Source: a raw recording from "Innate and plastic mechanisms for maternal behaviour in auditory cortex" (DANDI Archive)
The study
Mouse pups away from the nest emit ultrasonic distress calls, and virgin females co-housed with a mother and litter can learn to retrieve them. The authors imaged calcium in excitatory or inhibitory neurons of female auditory cortex during pure tones, recorded pup calls and tempo-morphed calls, before and after experience with pups.

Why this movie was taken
It is one of many recordings collected to compare cortical responses across sounds and stages of experience. This is virgin female NV39 (C57BL/6), co-housed and imaged in vivo after she had begun to retrieve pups; she was tested for retrieval every 12 hours. Prototypical calls (with the most common interval between syllables) were played; the session name lists 71b, j6a and 61f. Sound times are not stored, so no change can be matched to a call. One grey panel shows two-photon imaging of a calcium indicator (type not recorded) in excitatory neurons; cells brighten as calcium rises with firing. The clip is an excerpt (raw frames 873-1106 of 1220), 0-59.14 s on its own clock, about 0.26 s per frame, with a 3-frame (0.8 s) running mean and light smoothing that blur brief events. Contrast is fixed; motion and bleaching are uncorrected. Scale not recorded; the picture may be rotated or mirrored.

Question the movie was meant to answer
Which excitatory neurons, if any, change in brightness while prototypical pup calls are played at this stage, when, and for how long?

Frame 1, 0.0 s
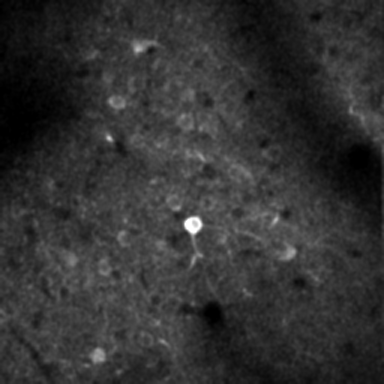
Excitatory neurons in this female's auditory cortex sit in a felt of dendrites and axons, the neuropil, fed by blood vessels. Sound reaches them mainly through the thalamus and neighbouring cortical cells, while local inhibitory neurons limit how many fire and for how long. Spikes open voltage-gated calcium channels; calcium rises quickly in the soma and is cleared over a fraction of a second to seconds, so the indicator follows firing with a lag. The recording asks which of these cells respond to pup calls with the usual syllable rhythm, now that she retrieves pups.

At this moment most labelled somata are faint rings barely above the neuropil, with indicator in the cytoplasm and little in the nucleus, which fits low calcium and the sparse firing known in auditory cortex. One neuron far outshines the rest, and its branching dendrite is filled too. It may be firing, or it may simply hold more indicator or be unhealthy with chronically high calcium; only a change over time can tell. A few other somata are moderately bright. The broad dark bands are probably shadows of overlying surface vessels, and the small dark spots are probably capillaries or unlabelled cells, so silence there means little.

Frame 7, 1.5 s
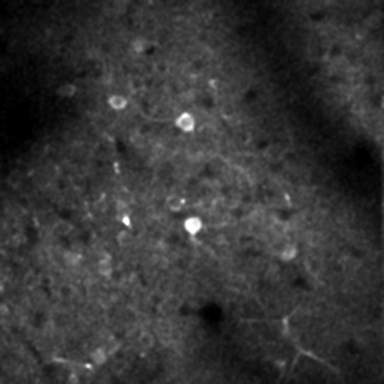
A second excitatory neuron, in the upper field, begins to fire, probably in a short burst. Its soma, a faint ring until about 0.8 s, brightens at 1.0 s and strongly by 1.5 s while its nucleus stays darker, and a thin process beside it becomes visible. A ring-shaped soma to its upper left rises more modestly over the same second. From 1.0 s a branched dendrite also lights up far away with no soma in view, so it probably belongs to a neuron above or below this plane, and a small triangular spot and a neurite near the lower edge brighten too; they are probably dendrites or axons. These onsets fall within about half a second. That suggests shared input, perhaps a call, but spontaneous network activity would look the same. Vessels hold their places, so a large focus shift is unlikely, yet the background texture changes slightly while the neurites are bright, and a small depth movement could have brought some of them into the plane.

The brightest neuron was at least partly active, not just overfilled: its dendrite fades while its soma stays near the display limit and its nucleus fills in by 0.8 s. Calcium probably clears faster from the thin dendrite, with its high surface-to-volume ratio, and reaches the nucleus late.

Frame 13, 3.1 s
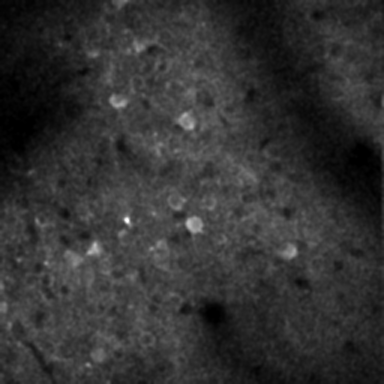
The two bright neurons appear to be clearing calcium after their burst. Both somata dim steadily from about 1.8 s and are grey by 3.1 s, and the upper-left soma falls back from about 2 s, while the right-hand soma holds its level. A fall over more than a second suits extrusion and pumping into stores, plus the indicator's slow off-rate, with little new firing. The brightest cell is therefore not chronically calcium-loaded.

The rates are a little uncertain because the plane probably shifted slightly in depth, mostly around 2.0–2.6 s, when new rings and dark spots come into view. The branched dendrite's signal is gone by about 2.6 s, as expected whether a thin dendrite cleared quickly or left the plane. The small triangular spot to the left of the brightest neuron behaves differently: it stays bright to about 2.3 s and then decays gradually, still visible at 3.1 s, so it probably carries a real calcium transient in a neurite. A triangular, probably pyramidal soma at lower left that emerges from 2.3 s and brightens to 3.1 s may simply have entered the plane, so it is not clear evidence of firing.

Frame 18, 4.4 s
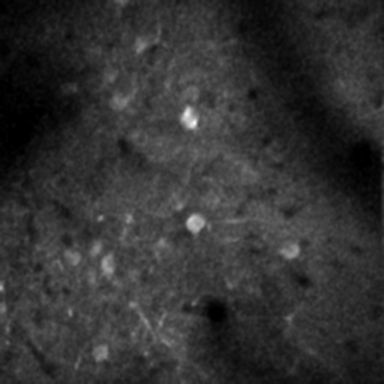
One neuron near the middle of the field probably fired again soon after 3.1 s, and another soma brightened only as it faded. The central cell's cytoplasm brightens around a darker nucleus by 3.6–3.8 s, along with a thin process leaving the soma; by 4.4 s the rim has dimmed and the nucleus looks nearly as bright. That order fits calcium entering at the membrane and equilibrating into the nucleus later, although a section moving through the nucleus could mimic it.

The second soma, nearer the top, dims until about 3.8 s, then flares by 4.4 s. It becomes uneven and two-lobed as it does, so firing and entry of a different part of the cell, or of a neighbour, cannot be separated.

The tissue began a larger movement after 3.8 s: ring-shaped somata and capillary spots fade while different dendrite segments appear in turn. Such changing segments suggest sectioning rather than spreading activity.

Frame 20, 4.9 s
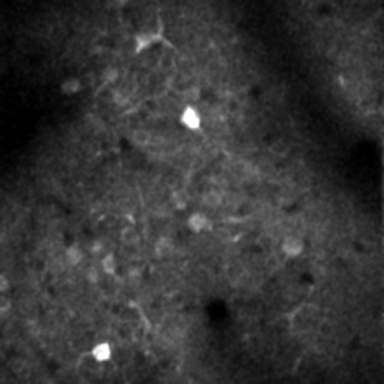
A neuron near the bottom of the field probably fired a burst, while the upper neuron's calcium kept climbing. The lower soma is an even grey at 4.4 s, has a bright rim around a darker nucleus at 4.6 s, and reaches the display limit across its whole profile by 4.9 s. It keeps its outline and place while most neighbours hold or dim, so calcium influx explains this better than movement alone. The running mean may stretch a briefer rise.

The upper soma now fills one compact outline, which favours firing in a single cell over the neighbour suggested at 4.4 s. The two rises are staggered but overlap, as shared input or independent spontaneous firing could produce. The central cell dims, consistent with calcium clearance.

Depth is still shifting: ring-shaped somata come into view at the left edge, and a dark vessel segment vanishes near the lower cell. The triangular soma and its branched dendrite at the top, which brighten together, could therefore be firing or moving into focus.

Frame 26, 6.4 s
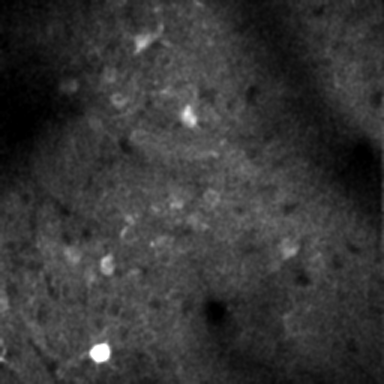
The upper neuron's calcium probably began to clear, while the lower neuron stayed heavily loaded. The upper soma sits at the display limit until about 5.4 s, then falls over the next second. A decline this gradual suits pumping out of the cytosol after firing stops, although the soma becomes uneven again by 6.4 s, so sectioning may add to it. The lower soma stays at the limit throughout, about 1.5 s, with its nucleus filled in. Longer firing or a larger calcium load could do this, and clipping would hide an early decline. Its thin process fades by 6.4 s, from faster clearance or from leaving the plane.

The central cell sinks almost into the neuropil, and its outline breaks up. Depth shift probably contributes: dendrite segments vanish while rings with dark nuclei emerge nearby. A soma at lower left also brightens modestly from about 5.6 s, but its changing profile leaves firing uncertain. No synchronous population response is evident.

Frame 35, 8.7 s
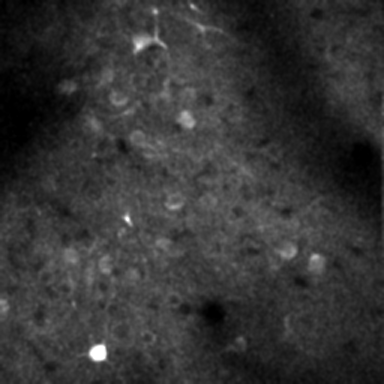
The lower neuron stays at the display limit through 8.7 s, nearly four seconds in all, so a single brief burst now looks less likely. Repeated firing could keep refilling the cytosol with calcium, or a very large load may clear slowly out of sight above the limit. The upper neuron keeps dimming gently, consistent with continued calcium clearance.

A row of beads lights up between 6.7 and 7.2 s and fades by 8.2 s. The beads may be varicosities of an axon or parts of a spiny dendrite with a calcium transient, but other puncta come and go then, and the triangular neuron's branch vanishes by 7.7 s and returns, so movement in depth is at least as likely.

A soma at the right emerges by 7.7 s and persists while its neighbour changes little, so it may have fired or entered the plane. The central cell reappears as a thin rim around a dark nucleus, supporting sectioning as a cause of its earlier disappearance.

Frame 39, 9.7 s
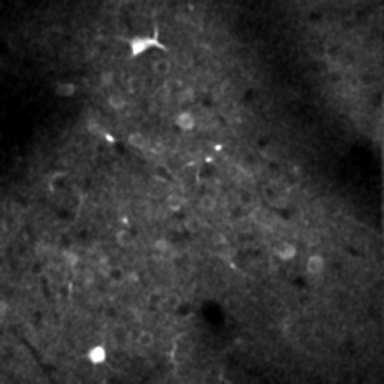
The triangular neuron at the top most likely fired a burst as the tissue settled back toward its earlier depth. Its soma and the base of its processes start to brighten by 8.4–8.7 s and reach the display limit by 9.2 s. They stay there at 9.7 s even though the surrounding texture by then again resembles that of the first seconds, when the same soma was only moderately bright. Calcium influx explains that better than sectioning alone, although the changing depth adds to it and takes the far end of the upright dendrite out of view.

Many other changes between 9.0 and 9.7 s cannot be read as firing. The right-hand soma from 7.7 s goes from a filled patch to a ring around a darker nucleus, a new ring appears below the triangular neuron, a dark vessel segment sharpens at lower left and the branched dendrite at the top disappears, all as expected of a moving plane. The bright spots that emerge from 9.2 s are probably neurites cut crosswise, and could be active or newly in plane.

The lower neuron stays at the display limit, now nearly five seconds, through this shift, which supports a truly large or sustained calcium load.

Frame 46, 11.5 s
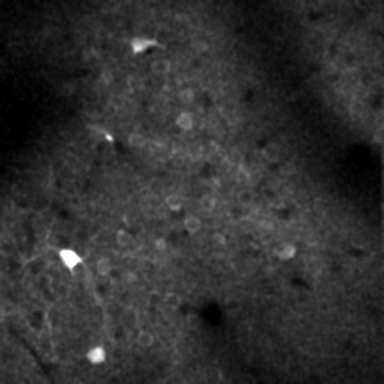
A pyramidal-looking neuron at lower left most likely fired strongly. Its soma is a faint patch until 10.5 s, clearly brighter by 10.8 s and at the display limit by 11.3 s, as thin processes leading away from it come into view. Spikes propagating back into dendrites and opening calcium channels there would explain this. The plane had nearly settled by 10.8 s, and the steepest rise came afterward while nearby rings held steady, so movement alone is unlikely. A smaller neighbour brightened slightly from 10.2 s and had faded by 11.5 s, perhaps a weak response or sectioning.

The bottom neuron finally drops below the limit by about 11.3–11.5 s, consistent with calcium clearance and against permanently high indicator, although its outline turns angular, so sectioning may contribute. The triangular neuron dims smoothly from about 10 s with its soma still in view, which also fits clearance after its burst; its upright dendrite is lost sooner, either because thin processes clear first or because it leaves the plane. Activity still looks sparse and staggered rather than population-wide.

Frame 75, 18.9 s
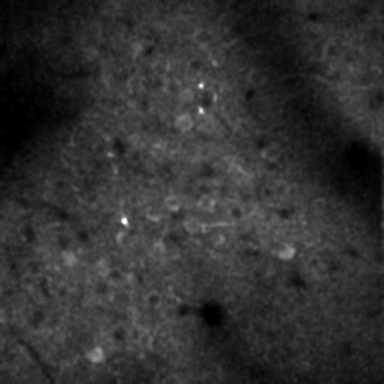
Three strongly loaded neurons returned toward resting calcium, while a cell near the middle of the field probably fired. The lower-left neuron stays at the display limit until about 13 s, then falls most steeply by 14.1 s and more slowly to a faint patch at 18.9 s. Its dendrites fade earlier, fitting faster clearance from thin processes. The bottom and triangular neurons decline over the same seconds, and the right-hand soma holds its level, arguing against bleaching.

Between 12.5 and 13.3 s a soma beside the lower-left neuron and a neurite near the lower edge appear, then fade within about a second. The same two came into view in the first three seconds and the background changes slightly, so a brief depth movement is likely, though they may also be active.

The central cell's rim brightens by 14.1 s, peaks near 15.4 s and is dim by 17.7 s while adjacent rings barely change, so a burst with slow calcium removal is likely. A ring near the lower-left neuron strengthens at 17.4–17.9 s against an unchanged background, suggesting a weak calcium rise.

From 18.4 s several puncta, a short process and then the bottom soma brighten. A slight movement accompanies them, so active neurites and sectioning are both possible.

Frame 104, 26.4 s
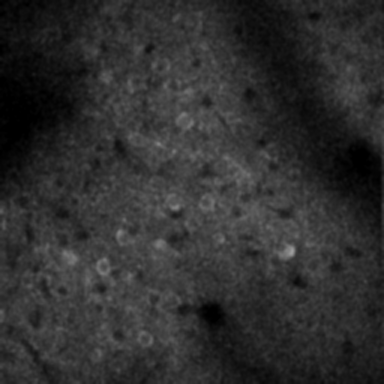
The imaged excitatory neurons enter a quiet spell after one more small rise. The bottom soma, which had begun to brighten at 18.7 s, peaks at about 19.2 s, well below its earlier plateau, then fades to a faint ring by 23.8–26.4 s, while the right-hand soma holds its level. A few spikes followed by slow extrusion and uptake into stores would fit. No soma shows a strong new burst, so if calls were played here they drove little lasting firing in these cells. Isolated spikes could still have passed unseen: in GCaMP6 mice, events of one or two spikes are mostly missed under ordinary population imaging (PMC8060029).

The bright spots near the central cell and around a dark, rounded profile in the upper field fade over about two seconds, after the tissue had already settled by about 20 s. That gradual loss suits calcium clearing from active neurites better than movement. Short neurite segments at 23.8 s, weak or gone by 25.1 s, could be brief dendritic or axonal activity or sectioning.

A lower-left ring sharpens from 25.6 to about 26.6 s with a dark nucleus while the texture around it stays the same. It is in the same place as the ring at 17.7 s, so a modest calcium entry in one cell is the likelier reading.

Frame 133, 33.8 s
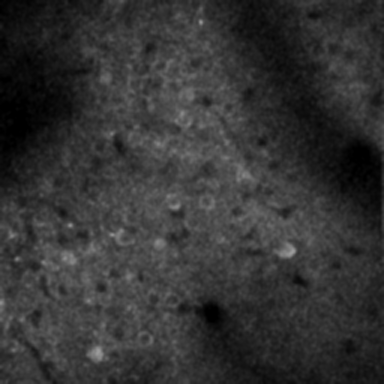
The bottom neuron, which stayed loaded for six seconds earlier in the recording, ends the quiet spell with a probable burst of spikes. Its soma is nearly lost in the neuropil at 26.4 s, moderately bright by 30.2 s and at the display limit by 30.7–31.5 s, with thin processes leaving it. It falls to about half of its rise by 33 s and is still above its earlier level at 33.8 s. The nearby ring and the right-hand soma barely change, so calcium entry followed by clearance explains this better than movement. This clearance takes about two seconds, so the earlier long plateau probably reflects sustained or repeated firing rather than a cell that always clears slowly.

Neurites to one side of this cell light up at 29.7–30.2 s, before its soma peaks, and have nearly faded by 32.5 s. At 30.5–31.0 s a thin arc runs from the soma to them, so some may be its own dendrites, though a process of another cell could simply cross there. The tissue moves slightly at about 30 s, which may add to their appearance.

The lower-left ring fades from 27.1 s to 28.9 s against a steady background, consistent with clearance of the modest calcium rise seen at 26.4 s. No population-wide response appears.

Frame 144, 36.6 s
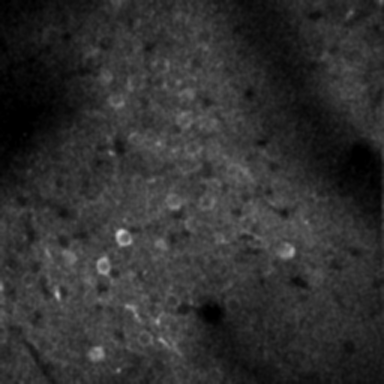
Two neighbouring excitatory neurons at lower left most likely fired almost together. The upper one is a dim, complete ring at 35.6 s, brighter by 36.1 s and intense by 36.6 s. The other is not distinguishable at 35.6 s, faintly ringed at 36.1 s and bright at 36.6 s. Both nuclei stay darker than the cytoplasm, as expected early in a calcium rise. The second cell may partly have entered the plane, but the ring near the lower edge and the right-hand soma barely change, so movement alone is unlikely. Shared input, possibly a call, or local spontaneous activity could recruit such a pair.

Neurite segments beside the lower ring appear abruptly by 35.3 s and dim as the pair brightens, while a different segment appears nearby at 36.6 s. New puncta and a ring in the upper field also emerge around 35.3 s, so a depth shift probably contributes, and the segments cannot be assigned to the pair.

The neuron that fired near 31 s dims slightly, consistent with continued clearance.

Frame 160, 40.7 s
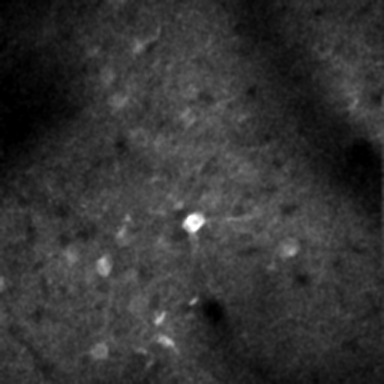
The pair stays active together for about two seconds with dendrites around it, and then another excitatory neuron near the middle of the field fires strongly. The upper cell of the pair holds its level until about 38.1 s and falls by 38.9 s, while the lower climbs to the display limit at 37.6–38.4 s, with thin processes visible and its nucleus filled in by 38.7 s, and then declines more slowly. A larger or longer burst in the lower cell would explain this.

Neurite segments to the left of the pair brighten with it, and a branched dendrite below flares from 36.9 s, peaks at 37.4 s and fades through 39.9 s while the ring beside it stays sharp. It is probably a real dendritic calcium transient. A hazy, soma-sized patch beside its thick end appears and fades over the same time and may be its parent soma, just outside the plane. Shared input to this small group, or connections within it, could recruit them together.

The middle neuron is a faint ring at 39.4 s and intense at 39.9 s, with a dark nucleus and a process, while adjacent rings barely change: a rapid calcium influx. By 40.7 s its nucleus is nearly filled, but rings elsewhere blur or vanish together, so the plane has shifted, making the lower cell's latest dimming uncertain as clearance.

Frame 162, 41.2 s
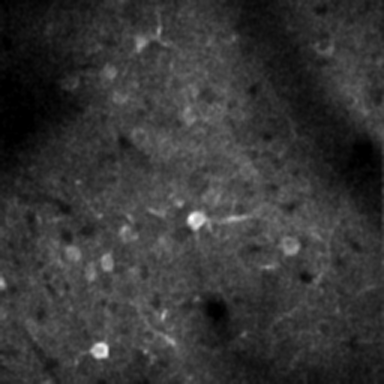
The bottom neuron fires another burst while the middle neuron is still loaded with calcium. Its soma is an even grey at 40.7 s, has a bright rim around a darker nucleus by 41.0 s and is brighter still by 41.2 s, with a thin process leaving it. That order fits calcium entering the cytoplasm before it equilibrates into the nucleus. The tissue is also moving, sideways and in depth: the right-hand soma changes from a filled patch to a ring, the triangular neuron's branches return and new rings and neurites sharpen. Still, this soma keeps its place among its neighbours and brightens far more than the others, so sectioning alone is unlikely. Its first large rise, at 4.6 s, also began during such a movement; a link to the animal's movement is possible, but only a guess, because it fired near 31 s with little movement.

The middle neuron stays intense, and a process running toward the right-hand soma now nearly meets it, so it may be this cell's dendrite coming into plane. The two onsets are about a second apart, which suits staggered recruitment, whether by sound or spontaneously, better than one synchronous volley.

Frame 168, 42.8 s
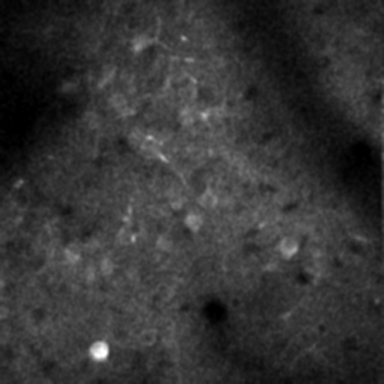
The middle neuron clears its calcium while the lower neuron's load spreads through its whole soma. The middle soma dims steadily from 41.2 s to a moderate grey by 42.8 s, and most of that fall comes before 42.5 s, while the right-hand soma and nearby rings hold fairly steady, so extrusion and store uptake explain it better than movement. Its process toward the right-hand soma is almost gone by 42.0 s, as expected if a thin dendrite clears first, although other neurites vanish then too and a small depth change may help.

The lower neuron keeps a darker nucleus until 41.7 s, then fills evenly by 42.2 s and stays near the display limit. Calcium equilibrating into the nucleus fits this, with or without further spikes.

From 42.5 s a slender neurite lights up in the upper field, with new puncta by 42.8 s. It could be dendritic or axonal activity, but somata blur and a dark vessel segment fades by 42.8 s, so the plane has probably shifted.

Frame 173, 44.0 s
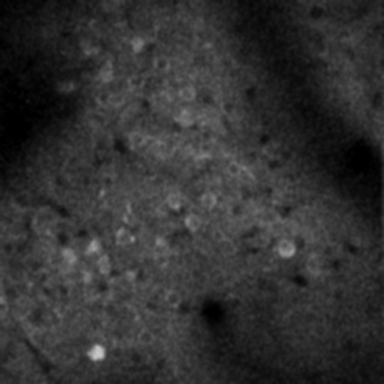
The plane most likely moved to another depth here, and no excitatory neuron shows a clear new burst. The upper field's slender neurite and puncta fade from 43.3 s and are gone by 43.8 s, together with the triangular neuron's branches, while a dark vessel segment, capillary spots and dim rings sharpen elsewhere. This favours the sectioning suspected at 42.8 s over neurite activity.

Several lower-left somata become distinct as part of this shift. One is absent at 43.3 s, faint by 43.5 s and still brightening at 44.0 s while its neighbours level off, so modest calcium entry is possible, but it emerges beside newly sharpened dark spots and may only be entering the plane.

The bottom neuron drops from the display limit but stays heavily loaded. Slow clearance would fit, although its outline turns angular as most of the dimming occurs, by 43.3 s, so sectioning probably contributes. The middle neuron returns to a dim ring around a darker nucleus, consistent with low calcium after its burst.

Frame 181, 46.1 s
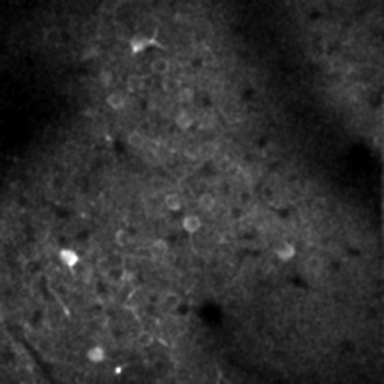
The lower-left neuron that fired strongly near 11 s most likely fired again. Its soma is a faint patch at 45.3 s, bright by 45.8 s and near the display limit at 46.1 s, with a thin process leaving it, while nearby somata barely brighten, so rapid calcium influx explains this best. Separate neurites below it light up by 45.8 s. They may be active dendrites of this or other cells, but no connection is visible.

A short neurite beside the lower ring had already brightened from 44.8 to 45.3 s and faded by 46.1 s while the ring stayed visible, so a brief dendritic or axonal transient is plausible.

The tissue was settling back to its usual depth over these seconds: the triangular neuron's branches return from 44.8 s, the right-hand soma becomes a partial profile, and the neighbouring soma suspected of calcium entry at 44.0 s is lost by 45.3 s, favouring sectioning there. The bottom soma remains far brighter after this return than before the movement, which confirms that its burst was real, and it now dims, consistent with clearance. At 46.1 s the middle neuron's rim brightens around a darker nucleus and a process appears, perhaps the start of another burst.

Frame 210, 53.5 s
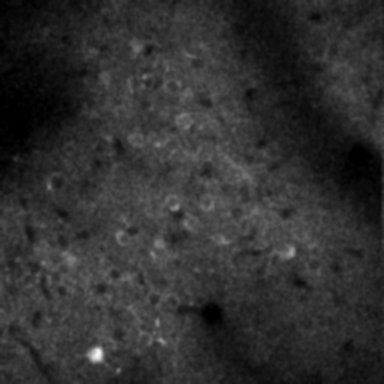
The middle neuron completes the burst suspected at 46.1 s, and later the bottom neuron fires again as many neurites light up. The middle soma is brightest near 47 s and dims through 49.7 s, consistent with calcium clearance. Its further fall by 50.9 s, as a process toward the right-hand soma appears, may partly be sectioning. The lower-left neuron drops most by 47.4 s, then fades slowly.

The bottom soma brightens modestly at 49.7 s, dims by 50.9 s, then is intense at 52.2 s, with a thin arc rising from it as it did near 31 s. Bright neurite segments light up from near it toward the middle neuron, with a few beyond the upper-right vessel. Most fade by 53.5 s while the soma stays loaded, as expected if thin processes clear first. Rings, dark spots and background texture hold their places as the segments appear, so real dendritic or axonal calcium transients are likely, some perhaps in the bottom neuron and others in cells outside the plane. This hints at shared activation, from sound or spontaneous, but few somata join.

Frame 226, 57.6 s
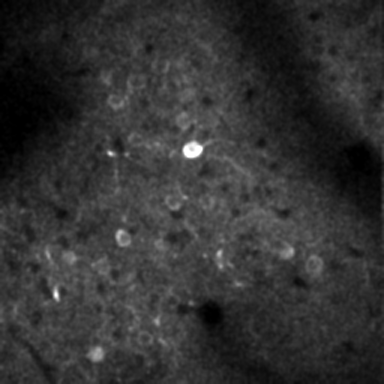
Several excitatory neurons and neurites probably become active within less than a second, a clear clustered activation. An upper-middle soma, indistinguishable from neuropil through 56.8 s, is at the display limit by 57.6 s, with a slightly darker nucleus and a thin process leaving it. This suits a strong burst with calcium influx still recent. The upper cell of the lower-left pair brightens more modestly around its dark nucleus, together with the same neurite segments to its left that joined the pair near 37 s; its partner brightens only slightly so far. The return of this combination after about 20 s suggests that these elements share input or connections. The bottom soma also rises a little. Other segments light up farther away while several rings and dark spots hold their places, so movement alone is unlikely. Sound or spontaneous activity could recruit them, yet most somata stay dim.

Earlier, a neighbour of the right-hand soma appears as a bright ring by 56.3 s with long thin processes, which fade by 56.8 s before the soma dims. Faster dendritic clearance would fit, although rings emerging elsewhere allow some slight depth shift. The bottom neuron had fallen most by 54.3 s, then more slowly, consistent with calcium clearance before its small new rise.

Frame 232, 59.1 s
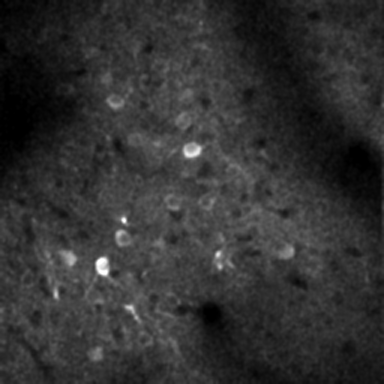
The lower cell of the lower-left pair fires a burst again, prolonging the cluster of activity that began near 57.6 s. Its dim soma becomes a clear ring by 58.1 s and reaches the display limit by 58.9 s, with two thin processes leaving it. Calcium influx explains this best, since most nearby somata hold or dim. The lower-left neuron that fired near 11 and 46 s brightens earlier, peaks around 58.4 s at a lower level and partly declines, and the branched dendrite below, last bright near 37 s, begins to light by 59.1 s. The pair, the left-hand segments and this dendrite have therefore taken part in both clusters, with staggered onsets, as shared input or local connections could produce.

The upper-middle neuron dims through 58.9 s, consistent with calcium clearance, but its profile flattens and brightens slightly at 59.1 s, so sectioning may contribute. The ring beside the right-hand soma fades smoothly, which also fits clearance. The small spot above the upper cell of the pair, which flashed in the first seconds, brightens again and is probably an active neurite, though a slight movement cannot be excluded.

Over this excerpt, a few neurons show transients lasting about one to several seconds; none can be tied to a call.

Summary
Excitatory auditory cortical neurons receive sound-driven input through the thalamus and neighbouring cells, while local inhibition limits their firing. Spikes admit calcium, which is then extruded or stored, so the indicator rises quickly and decays slowly. Most somata here stayed dim, and the activity came from a small set of neurons, several of which fired repeatedly.

The middle neuron was bright at 0 s and rose again near 3.8, 15.4, 40.5 and 47 s. An upper neuron rose at 1.5 and 5 s and the triangular neuron at 9.5 s. The bottom neuron stayed at the display limit from 4.9 to about 11.3 s and rose again, more briefly, near 31, 42 and 52.5 s, with smaller rises near 19, 50 and 57.7 s. One lower-left neuron fired near 11.3 and 46 s and weakly at 58.4 s. A nearby pair fired near 37 s and again from 57.3 s, both times with the same neurites. A quiet spell ran from about 20 to 30 s. The tissue was clearly displaced, sideways and in depth, only at about 4–9 s and 41–45 s; smaller movements leave some minor changes ambiguous.

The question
The movie answers this partly. It shows which neurons probably changed, when and for how long, but not whether calls drove them. The clearest rises are in the bottom neuron (from 4.6 s, high for over six seconds; 30.7–33 s; 41–46 s; 52–54 s), a lower-left neuron (10.8–14 s and 45.6–47 s), the lower cell of the pair (36.6–41 s, and from 58.4 s to the end), the middle neuron (39.9–42.8 s and 46.5–49 s) and an upper-middle neuron (from 57.1 s, dimming by 58.9 s). Smoothing, clipping and movement make durations approximate, and events of one or two spikes may be missed (PMC8060029). Without sound times, evoked and spontaneous firing cannot be separated, and this movie alone cannot show an effect of maternal experience.

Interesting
1. The bottom neuron stayed loaded for over six seconds once, but fell by about half within roughly two seconds of its later peaks near 31 and 52.5 s. Slow clearance is therefore an unlikely explanation for the plateau; sustained or repeated firing is likelier. In trained mice, about 5% of superficial auditory neurons give prolonged bursts to a learned sound (PMC7459331); whether this cell does so for pup calls is a guess. Cell-attached recording with sound times would test it.

2. The lower-left pair, neurites to its left and a branched dendrite brightened together near 37 s and again at 57–59 s. The pair and the left-hand neurites also rise together in a second recording of the same field from this mouse. I am fairly confident that they form a recurring co-active group; common input, local connections or neurites belonging to the pair could all explain it. Volumetric imaging aligned to calls would separate these.

3. The two large displacements took the tissue to a similar depth, and both coincided with a rise in the bottom neuron. Brain movement may accompany body movement, which is known to influence auditory cortex (PMC13326863). The displacement is clear; the link to firing is a guess, since the same neuron also fired near 31 and 52 s with little movement. Video and pupil recording with a calcium-independent reference label would test it.

